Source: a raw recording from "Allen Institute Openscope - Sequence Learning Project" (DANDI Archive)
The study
Head-fixed mice on a running wheel passively watch three 2 s greyscale natural movie clips (A, B, C) while a multi-plane two-photon microscope images four visual cortical areas at two depths each. Random-order sessions come before and after training sessions, in which A-B-C repeats for 50 min and is followed by 20 min of random order. The project asks whether neurons come to predict a learned sequence, and whether this is common to several areas.

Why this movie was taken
It is one excerpt of many, not chosen for its content. Awake female mouse 703102 (143 days, Cux2-CreERT2;Camk2a-tTA;Ai93) is in training, repeats 433-443 of 500, 43 min in, with 4 earlier training sessions on record. Area PM, 175 µm deep, one plane. GCaMP6f in upper-layer excitatory neurons brightens when a cell fires. Left: fluorescence, fixed contrast. Right: same field, dF/F against each pixel's median in this clip, black 0% to white +50%; flickering speckle is noise. Pixels 1.21 µm; 142 frames, 0-59.32 s, about 0.42 s apart, each averaging 4 raw frames; smoothed, motion-corrected by the authors. The clip opens during C; A starts at 0.8 s, B at 2.8 s, C at 4.8 s, then each every 6 s, without gaps. Recorded running speed is 0 throughout.

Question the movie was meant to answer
Which cells, if any, change brightness, when, and is there any relation to the clips?

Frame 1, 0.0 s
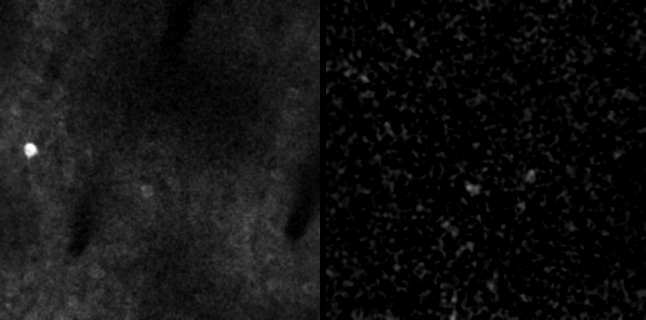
In this patch of area PM, a higher visual area, upper-layer excitatory neurons receive input from primary visual cortex and from one another. When one fires, calcium enters through voltage-gated channels and GCaMP6f brightens, then fades over several hundred milliseconds as calcium is cleared, so each 0.42 s frame reports recent spiking rather than single spikes. Most somata here are faint against the diffuse glow of surrounding processes, as expected if firing is sparse, and the dark elongated gaps are probably blood vessels, which absorb light and contain no indicator.

The mouse is still and has seen A-B-C more than 400 times today. The experiment asks whether firing follows each clip's content or comes to anticipate the next one; with a fixed order, timing alone will struggle to separate the two.

As clip C plays, the population is mostly quiet. A ring-like soma near the centre is modestly above its own median, so it has probably fired recently, while a weaker patch beside it is less certain. The brightest soma, near one edge, shows no clear rise in dF/F: its strong resting signal could reflect high indicator expression, an indicator-filled nucleus or chronically raised calcium, and is not evidence of firing now. One frame cannot tie any of this to C.

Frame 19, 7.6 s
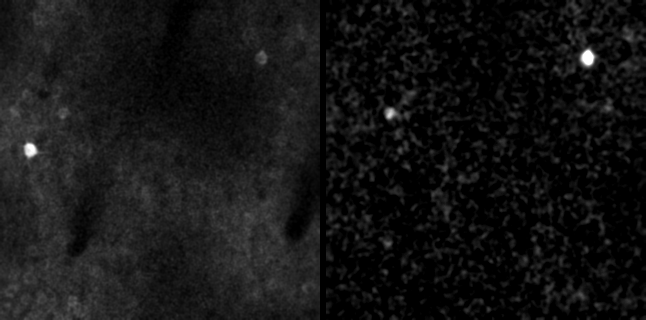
Two neurons fire early in both presentations of A, the first sign that activity here follows the sequence. One near the upper edge and one on the opposite side, near the persistently bright soma, are strongly raised at 1.3 s, about 0.5 s into A. Both are back near baseline by 2.5 s and up again from 7.2 s, 0.4 s into the next A, the second more weakly. Two neighbours at the lower edge and a soma below the upper neuron join this second A, whereas another lower-edge cell that fired strongly in the first A stays dark.

C recruits others. The central ring-shaped soma is strongly raised at 5.5 s, 0.7 s into C, and a neuron above the bright soma fires late in both Cs, at 0.4 and 6.3 s, with an adjacent cell the second time. Late in B, at 4.6 s, two lower-edge cells rise modestly.

Different sparse subsets thus probably respond to particular clip features. With two cycles and a fixed order, a response to A's opening, to the transition or to learned timing would look alike. The bright soma stays flat, so it gives no evidence of changing activity.

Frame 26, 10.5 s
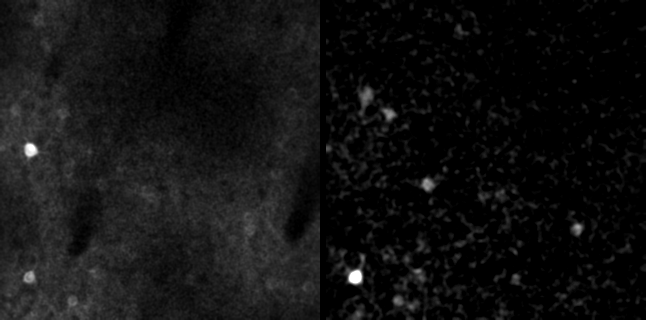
The population passes from a quiet stretch into its broadest co-activation so far, late in B and before C begins at 10.8 s. The upper-edge neuron's A response mostly fades by 8.0 s and is gone by 8.4 s, consistent with a brief burst followed by calcium clearance. Few cells stand out until 9.7 s, when a soma just beside the central ring cell and another well above the persistently bright soma rise modestly; the central one stays raised at 10.1 s, as it was at the same phase of the previous B.

By 10.5 s, a neuron below the bright soma has jumped from near baseline to strong dF/F within one frame, so its spiking is probably recent. It also rose, more weakly, late in the previous B at 4.6 s. Several scattered somata rise with it while the tissue between them stays dark, arguing against a field-wide brightness shift. One is the A neuron near the bright soma, so its firing is not confined to A; another is a lower-edge cell that was also up at 4.6 s.

Two cycles with the same late-B cells make chance less likely. Late-B imagery probably drives them through shared input, but anticipation of C would look the same.

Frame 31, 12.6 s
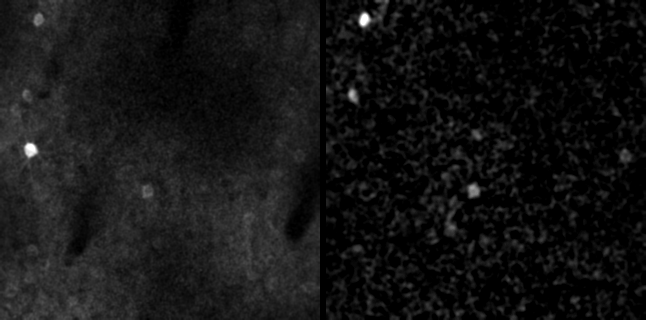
The population hands over from the late-B group to a different set as clip C plays. The neuron below the persistently bright soma declines through 10.9 s to a weak trace at 11.4 s, as expected when a short burst ends and calcium is cleared.

By 11.4 s, 0.6 s into C, the central ring-shaped soma has jumped sharply. It dims at 11.8 s, rises again at 12.2 s and fades by 12.6 s, suggesting two bouts of spiking. Its dark centre fits GCaMP6f excluded from the nucleus. It has now been raised in all three C presentations, strengthening its link to C, though with variable strength.

At 12.2 s an adjacent pair near the bright soma rises, probably the pair seen at 6.3 s, at nearly the same point in C. A neuron near the upper edge on that side also fires strongly, before A starts at 12.8 s. Late-C imagery could drive it; anticipation of A remains possible but untested.

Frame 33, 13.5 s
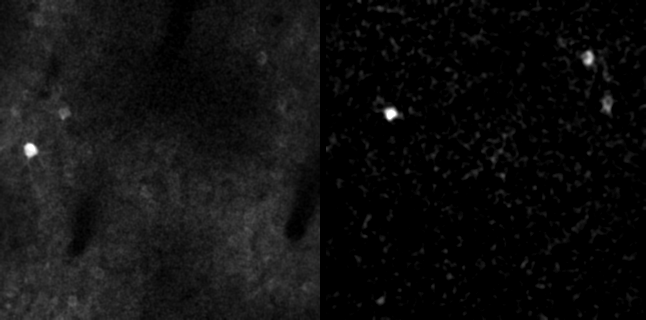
The A-responsive cells fire for a third time as the late-C group switches off. The strong upper-edge late-C neuron is still bright at 12.6 s, dims by 13.0 s and is gone by 13.5 s; the cell above the persistently bright soma and the central ring-shaped soma, still modestly raised at 12.6 s, are already near baseline at 13.0 s, as expected when spiking stops and calcium clears.

At 13.0 s, 0.2 s into A, the two earlier A neurons are just rising; by 13.5 s both are strong, the one near the bright soma most of all, though it was the weaker in the previous A. Recurring across three cycles makes chance unlikely, while amplitude varies from trial to trial. A soma below the upper A neuron joins faintly, as it did in the previous A, and so does one of the two lower-edge neighbours active then; the lower-edge cell that fired in the first A stays dark again.

The early rise fits drive by A's opening frames, but at 0.42 s sampling a start slightly before onset cannot be excluded.

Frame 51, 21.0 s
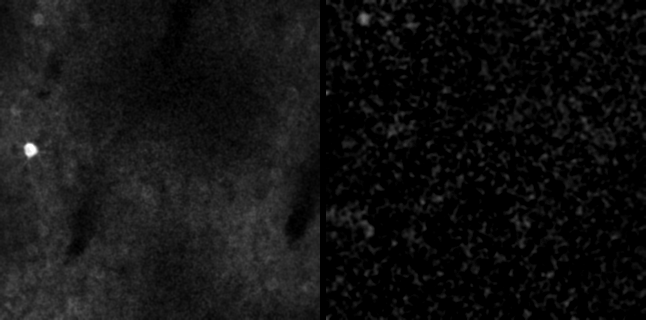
The central ring-shaped soma fires for a fourth time with C and the A-onset group for a fourth time with A, so both links to the sequence hold. The ring cell is strongly raised at 17.2 s, 0.4 s into C, with its cytoplasmic ring plain in the raw fluorescence; it is weak by 18.5 s and near baseline by 19.8 s, as expected once spiking stops and calcium clears. The modest rise at 16.0 s, during B, lies slightly to one side, in the neighbour also active in mid-B at 9.7 s, so it is not evidence of anticipation of C.

At 19.4 s, 0.6 s into A, the A cell near the persistently bright soma is again strong, with the soma below the upper A neuron and a lower-edge cell, while the upper neuron itself rises only weakly. All are dark by 19.8 s, so the burst was brief.

Late in C, at 18.5 s, a soma below the ring cell rises as it did at 6.3 and 12.2 s. The upper-edge late-C neuron rises modestly then, but also around A-to-B at 14.7 and 20.6-21.0 s, so it is not selective for C. The late-B group returns only in part: its leader and a lower-edge cell are weak, and a cell left of the ring is moderate, at 16.4-16.8 s.

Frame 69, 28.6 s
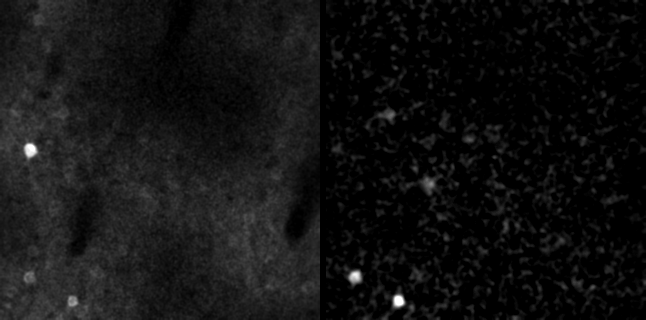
The ring-shaped soma fires with C for a fifth time. It is up by 23.1 s, 0.3 s into C, among the strongest transients so far at 23.6 s, and near baseline by 24.8 s after a small second rise late in C. It shows no clear rise 0.5 s before C at 22.3 s, or 0.2 s before the next C now, so drive by C's early imagery fits better than anticipation.

As A begins, a lower-edge soma is bright at 24.8 s. By 25.2 s the A cell near the persistently bright soma is saturated, with the two lower-edge neighbours and the soma below the upper A neuron; only the upper neuron is silent. A neighbour beside the ring cell rises later in A, at 26.1 s.

The upper-edge late-C neuron is strong from 26.5 s, late in A, until early B, its clearest A-to-B response so far. A separate lower-edge cell on the opposite side fires 0.5-0.7 s into B at 21.5 and 27.3 s. Now, 1.8 s into B, two other lower-edge neurons are strongly active. One is the neuron that led the late-B burst at 10.5 s; its partner, weaker then, also fired strongly just before C at 22.7 s, so a late-B link is firming.

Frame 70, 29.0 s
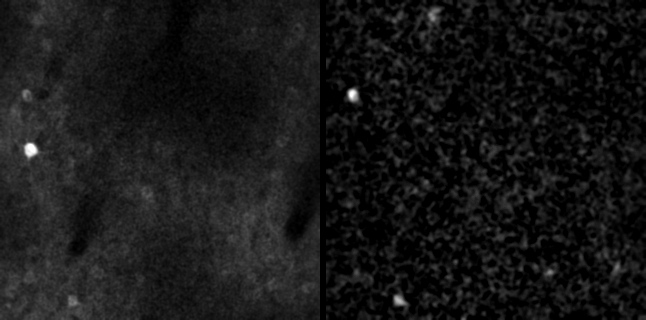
The population changes over as B gives way to C: one burst ends while another neuron begins firing. Of the two lower-edge neurons active at 28.6 s, the one below the persistently bright soma is back near baseline and its partner has dimmed but is still raised. Both have probably stopped or slowed spiking, with calcium clearing sooner in the first, which may have fired earlier or less.

A neuron above the bright soma has jumped from baseline to strong dF/F within one frame, 0.2 s into C, and its ring is now plain in the raw fluorescence. It may be the cell in that position active late in C at 12.6 s, but this is a different phase of the clip. C's opening could just have driven it, although late-B drive or anticipation fits equally well at this sampling.

The central ring-shaped soma shows no clear rise yet, consistent with a response that follows C's onset. A soma at the upper edge rises only weakly.

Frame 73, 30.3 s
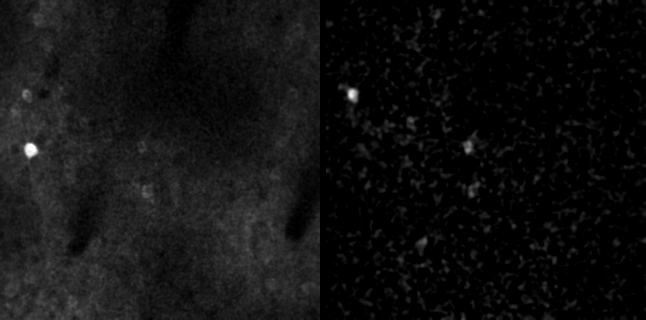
The ring-shaped soma fires with C for a sixth time, and its timing is now tighter. Near baseline 0.2 s into C, it is strongly raised at 29.4 s, 0.6 s into the clip, and has nearly faded by 29.9 s. This again favours drive by C's early imagery over anticipation. It is slightly raised again at 30.3 s, a weaker echo of its second bout at 12.2 s.

The neuron above the persistently bright soma fires two separate bursts within this C. Its first transient is almost gone by 29.4 s, implying a brief burst, yet it is strong again at 30.3 s, 1.5 s into C. Activity near this position rose at much the same phase at 6.3 and 12.2 s, so a late-C feature probably drives it, though the coming A could also be anticipated.

A soma just above the ring cell joins modestly, while the remaining lower-edge B neuron falls silent, leaving a different sparse set active late in C.

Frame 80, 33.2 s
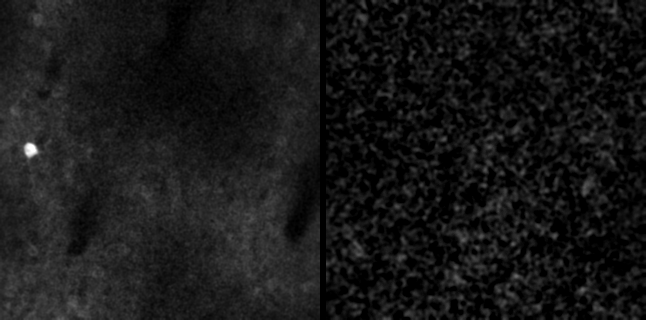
Firing passes from late-C cells to an A-onset group, which then goes quiet. At 30.7 s, just before A, the neuron above the persistently bright soma is fading as another below it jumps from baseline to strong dF/F, its ring plain in raw fluorescence. That neuron is dark by 31.1 s, so its burst was probably brief.

At 31.1 s, 0.3 s into A, two adjacent somata above the bright soma and two side by side at the lower edge are raised, one of each pair strongly. The strong upper soma is the A cell near the bright soma, active early in every A so far, and the soma below the upper-edge A neuron joins; the upper neuron shows no clear response. The stronger lower-edge cell was already weakly raised at 30.7 s, so late-C drive or anticipation could contribute, although frame averaging blurs this onset.

By 32.0 s only weak traces remain, and few cells rise through B's opening. The field-wide glow at 33.2 s is not a population burst: it lifts vessel interiors, which hold no indicator, by about as much as the tissue, so it is probably stray light from the clip on the monitor.

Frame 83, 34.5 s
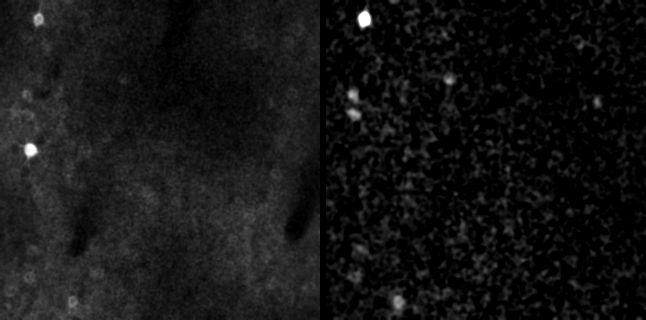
The population goes from quiet B-opening activity to a scattered co-activation just before C. At 33.7 s, 0.9 s into B, a neuron below the persistently bright soma jumps from near baseline to strong dF/F. It is dimmer at 34.1 s and only a weak trace by 34.5 s, as after a brief burst. A central soma rises modestly over the same two frames and is gone by 34.5 s. Modest central rises also came 0.9-1.3 s into B at 9.7-10.1 and 16.0 s, so if these are one cell, a mid-B feature probably drives it.

By 34.5 s, 0.3 s before C, an upper-edge neuron fires strongly and two neighbours above the bright soma, a lower-edge cell and scattered others rise more weakly. This matches the 10.5 s co-activation in clip phase, strengthening a late-B link, although its strongest cell differs. Late-B imagery or anticipation of C could explain it. The upper-edge neuron may be the late-C cell, which would further weaken its selectivity.

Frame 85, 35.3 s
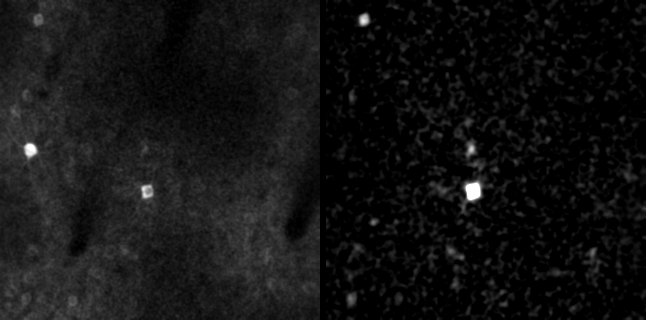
The ring-shaped soma fires with C for a seventh time, as the late-B group winds down. It shows no clear rise at 34.9 s, about 0.1 s into C, then saturates the dF/F scale by 35.3 s, 0.5 s in, with its cytoplasmic ring plain in the raw fluorescence. Such a jump within one frame suggests a burst of several spikes. The timing closely matches earlier cycles and again favours drive by C's opening imagery, though a learned response timed to follow the transition remains possible. A soma just above it rises modestly, perhaps the neighbour that joined at 30.3 s, then later in C.

Of the two neighbours above the persistently bright soma, the lower is near baseline by 34.9 s and the upper almost so by 35.3 s. The upper-edge neuron fades more slowly and is still raised, so it probably fired more, or for longer, across the B-to-C change.

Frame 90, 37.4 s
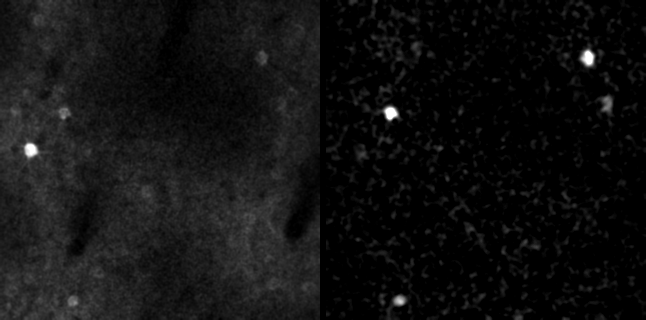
The A-onset group fires again as the C response ends, this time with the upper-edge A neuron, which was silent in the previous two As. At 37.0 s, 0.2 s into A, the upper neuron is rising and two lower-edge neighbours are active. By 37.4 s the upper neuron is stronger, the A cell near the persistently bright soma has jumped from baseline to strong dF/F, and one of the lower-edge neighbours remains raised. A faint soma below the upper neuron joins, as in earlier As. None was clearly raised at 36.6 s, so drive by A's opening imagery fits better than anticipation, and the stagger suggests slightly different preferred features.

Before this, the ring-shaped soma stays strongly raised until 36.2 s and is nearly dark by 37.0 s, outlasting its previous response, which probably means prolonged or repeated spiking. A compact neuron below it rises at 35.8 s, 1.0 s into C. The upper-edge late-C neuron dims, then fires again at 36.2 s, 1.4 s into C as at 12.2 s, restoring its late-C link without making it selective.

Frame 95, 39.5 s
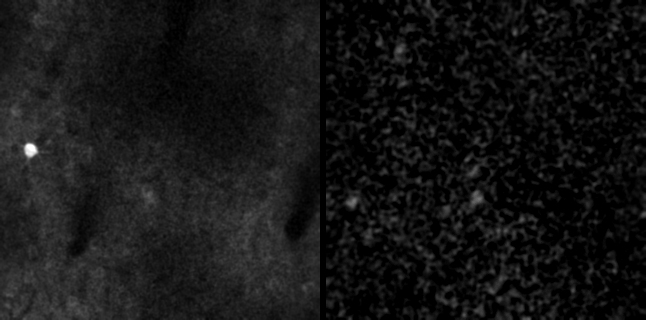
The early-A response ends and a different set fires around the A-to-B change. Both A neurons drop from strong to weak dF/F by 37.9 s and are nearly gone by 38.3 s, while the lower-edge A cell is already dark, so their bursts were brief and calcium cleared quickly.

A neuron further below the upper A cell then rises at 38.3 s, 1.5 s into A, and peaks at 38.7 s. It lies about a soma's width or more from the cell that joined at 37.4 s, so it is probably a separate neuron. The upper-edge late-C neuron also fires at 38.7 s, at the same phase as at 14.7, 20.6 and 26.5 s. Both are dark by 39.1 s, so late-A imagery or anticipation of B fits better than drive by B itself.

By 39.5 s, 0.7 s into B, a central soma and one below the persistently bright soma rise modestly. The central one is just beside the ring-shaped soma and is the cell active in mid-B at 9.7, 16.0 and 33.7 s, so its B link is now strong. The other lies well above the cell that fired in the previous B, so a different neuron has been recruited.

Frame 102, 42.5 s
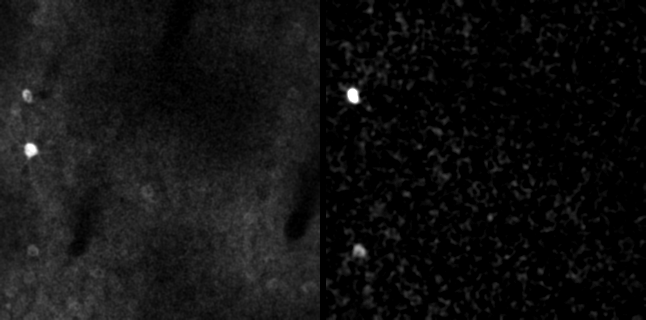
The population steps through late-B, C and late-C groups in the same order as before. At 40.4 s, 1.6 s into B, the late-B neuron below the persistently bright soma fires with a lower-edge cell that has not been conspicuous before. The late-B partner of 28.6 s, also at the lower edge, follows one frame later: at 40.8 s, just as C begins, it saturates together with a rise in a cell left of the ring-shaped soma. All have faded by 41.2 s. The late-B group thus keeps its members while their order varies.

By then, 0.4 s into C, the ring-shaped soma is up for an eighth time, more weakly than in the last cycle, and has faded by 42.1 s. It sits slightly to one side of the central patch seen at 39.5 s. A scattered lower cell is weakly raised with it.

After a quiet frame, the neuron above the persistently bright soma jumps to saturating dF/F at 42.5 s, 1.7 s into C, with its ring plain in the raw fluorescence, implying a strong burst. A cell below the bright soma joins, the one that fired in B at 33.7 s, so that cell is not tied to one clip. Late-C imagery is the likely drive, but A is only 0.3 s away, so anticipation remains possible.

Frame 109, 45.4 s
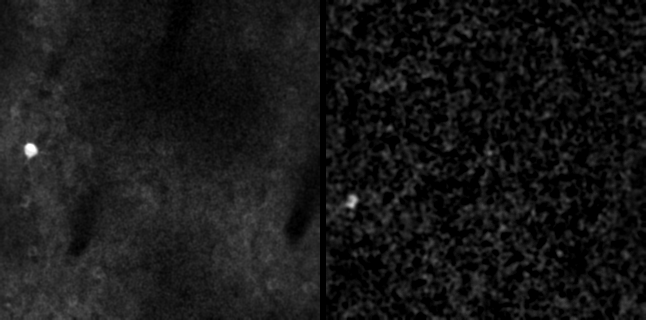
The A-onset group fires again, then only a few cells are active until B recruits one below the persistently bright soma. At 42.9 s, 0.1 s into A, the late-C neuron above the bright soma is already fading, while its partner below stays raised, so its spiking probably lasted longer. A lower-edge A cell is already bright, so its spikes came at or very near A's onset. By 43.3 s it dims as its neighbour rises, and the A cell near the bright soma jumps from baseline to saturation, almost vanishes by 43.8 s, then rises again at 44.2 s, a second, weaker burst 1.4 s into A. The soma below the upper-edge A neuron joins modestly, but the upper neuron itself shows no clear response. A's opening therefore drives a steady core of cells, with the upper neuron an optional member. Another lower-edge cell also rises at 44.2 s.

At 45.4 s, 0.6 s into B, the cell below the bright soma is the one raised early in the previous B, suggesting an early-B link. The brighter diffuse speckle has no somatic focus, appears inside vessels too and is not population firing.

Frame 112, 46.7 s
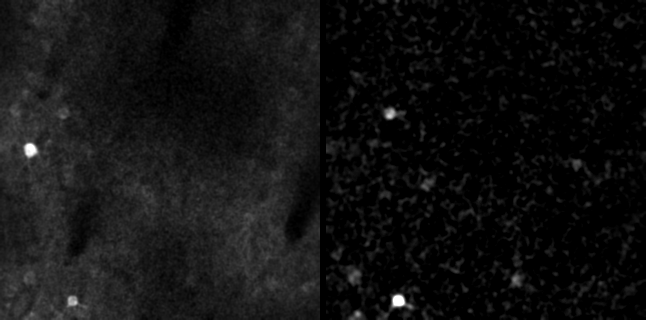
The population builds through mid-B into another scattered co-activation just before C. The early-B cell below the persistently bright soma is dark by 45.9 s, so its burst was brief. By then, 1.1 s into B, a neuron well above the bright soma has jumped from baseline to saturation, with its ring plain in the raw fluorescence, implying several spikes. It is much weaker at 46.3 s and gone by 46.7 s. It lies about two soma widths from the late-C cell and also rose modestly in mid-B at 9.7 and 21.9 s, so it is probably a mid-B neuron. The central soma beside the ring cell also rises at 45.9 s, as in every earlier B.

At 46.7 s, 0.1 s before C, a lower-edge neuron saturates from near baseline and the A cell near the bright soma fires strongly, while other somata rise weakly. The lower-edge neuron has been raised around every B-to-C change so far, so it is the most dependable member of a late-B group whose strengths vary. Late-B imagery is the likely drive. Anticipation of C remains possible, and frame averaging could let C's first moments contribute.

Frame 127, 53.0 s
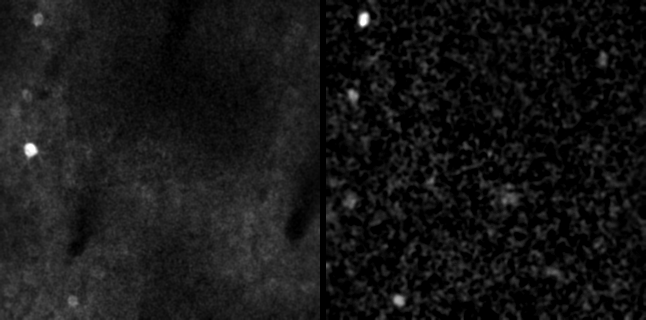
The same neurons keep firing at recurring clip phases. The ring-shaped soma rises for a ninth C at 47.1 s, 0.3 s in, saturates at 47.5 s and stays raised until 48.4 s, its ring visible in the raw fluorescence. It shows no clear rise 0.2 s into the tenth, so its response still follows C's onset.

As A begins at 48.8 s, two cells below the persistently bright soma are up. One was already weakly raised at 48.4 s, with the late-C cell above the bright soma, so late-C imagery or anticipation of A contributes there; the other is a lower-edge A cell. At 49.2 s the A-onset group fires strongly: both lower-edge neighbours, the A cell near the bright soma and the soma below the upper A neuron, which itself shows no clear response. The late-C cell joins at 49.6 s, so it serves more than one phase.

At 50.5 s, late in A, the upper-edge "late-C" neuron and a lower cell not prominent before fire strongly. The upper one fades through B, then fires strongly again from 52.6 s. The lower-edge neuron that saturated at 46.7 s is raised again near this B-to-C change, strengthening its link, though late-B imagery and anticipation remain inseparable.

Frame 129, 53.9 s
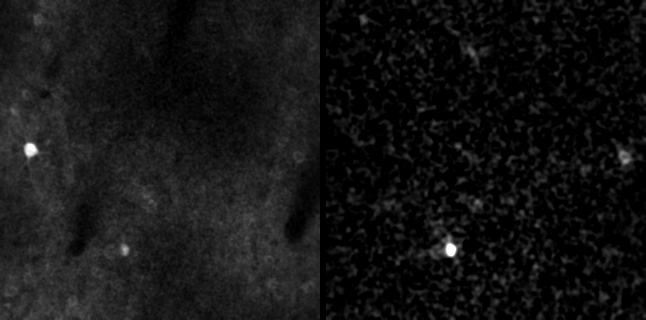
Early C imagery now recruits a different sparse set as the neurons active around the B-to-C change wind down. The upper-edge neuron drops sharply by 53.4 s and is only a trace by 53.9 s, and the lower-edge cell is almost gone by 53.4 s, as after brief bursts. A soma below the persistently bright one stays weakly raised until 53.4 s, then goes dark.

The ring-shaped soma shows at most a weak rise 0.6 s into this tenth C, so its response is recurrent but can nearly fail, perhaps through changing excitability or inhibition. A lower neuron rises modestly then; by 53.9 s a compact neighbour about one soma-width away saturates from near baseline, implying a strong burst. It also fired at 35.8 s, 1.0 s into C, but stayed quiet in the other Cs, so if C drives it, it does so only occasionally. A ring-like soma near the edge opposite the bright soma joins modestly.

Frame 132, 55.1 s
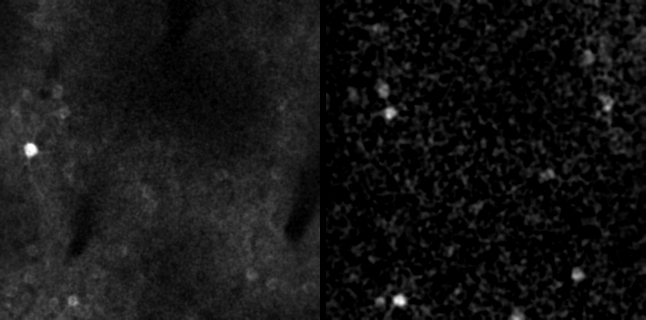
The population hands over from late-C firing to the A-onset group. At 54.3 s, 1.5 s into C, the neuron above the persistently bright soma jumps from baseline to saturation, its ring visible in the raw fluorescence. It stays strong at 54.7 s and is nearly gone by 55.1 s, again matching its late-C phase at 30.3 and 42.5 s. Meanwhile the compact neuron's calcium clears over about a second, as a neighbour fires briefly, the soma below the ring cell that was also active late in the first Cs.

By 55.1 s, 0.3 s into A, two adjacent somata above the bright soma and two side by side at the lower edge are up, one of each pair more strongly. These are the cells of 31.1 s, though the stronger lower-edge partner has switched, and none was clearly raised at 54.7 s, so drive by A's opening fits better than anticipation. The upper-edge A neuron and the soma below it join modestly, making this the broadest moment of activity so far. Another lower-edge cell was already raised before A, so late-C drive or anticipation remains possible there.

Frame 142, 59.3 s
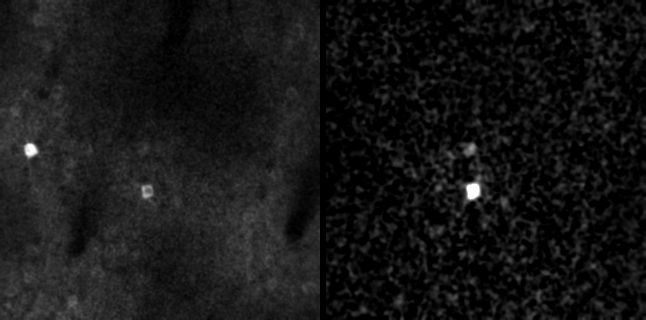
The ring-shaped soma fires again with C, closing the clip with one of its clearest links to the sequence. It shows no rise at 58.5 s or at 58.9 s, 0.1 s into C, then saturates by 59.3 s, 0.5 s in, its cytoplasmic ring plain in the raw fluorescence. After the near failure in the previous C, this shows a response whose strength varies while its timing holds. A soma just above joins modestly, as at 35.3 s.

Before that, the A-onset group peaks at 55.5 s and has largely faded by 56.0 s. Late in A, at 56.4 s, two upper-edge neurons, a central neighbour of the ring cell and a lower-edge neuron fire. One upper-edge cell, the "late-C" neuron, saturates at 56.8 s, just as B begins, and fades through B, supporting its A-to-B link with a start before B. The strong lower-edge A cell fires again across the B-to-C change, as in every earlier cycle, so it serves both phases.

Sparse, variable responses thus recur with clip phase. The ring cell favours drive by C's early imagery, but fixed order cannot exclude learned timing.

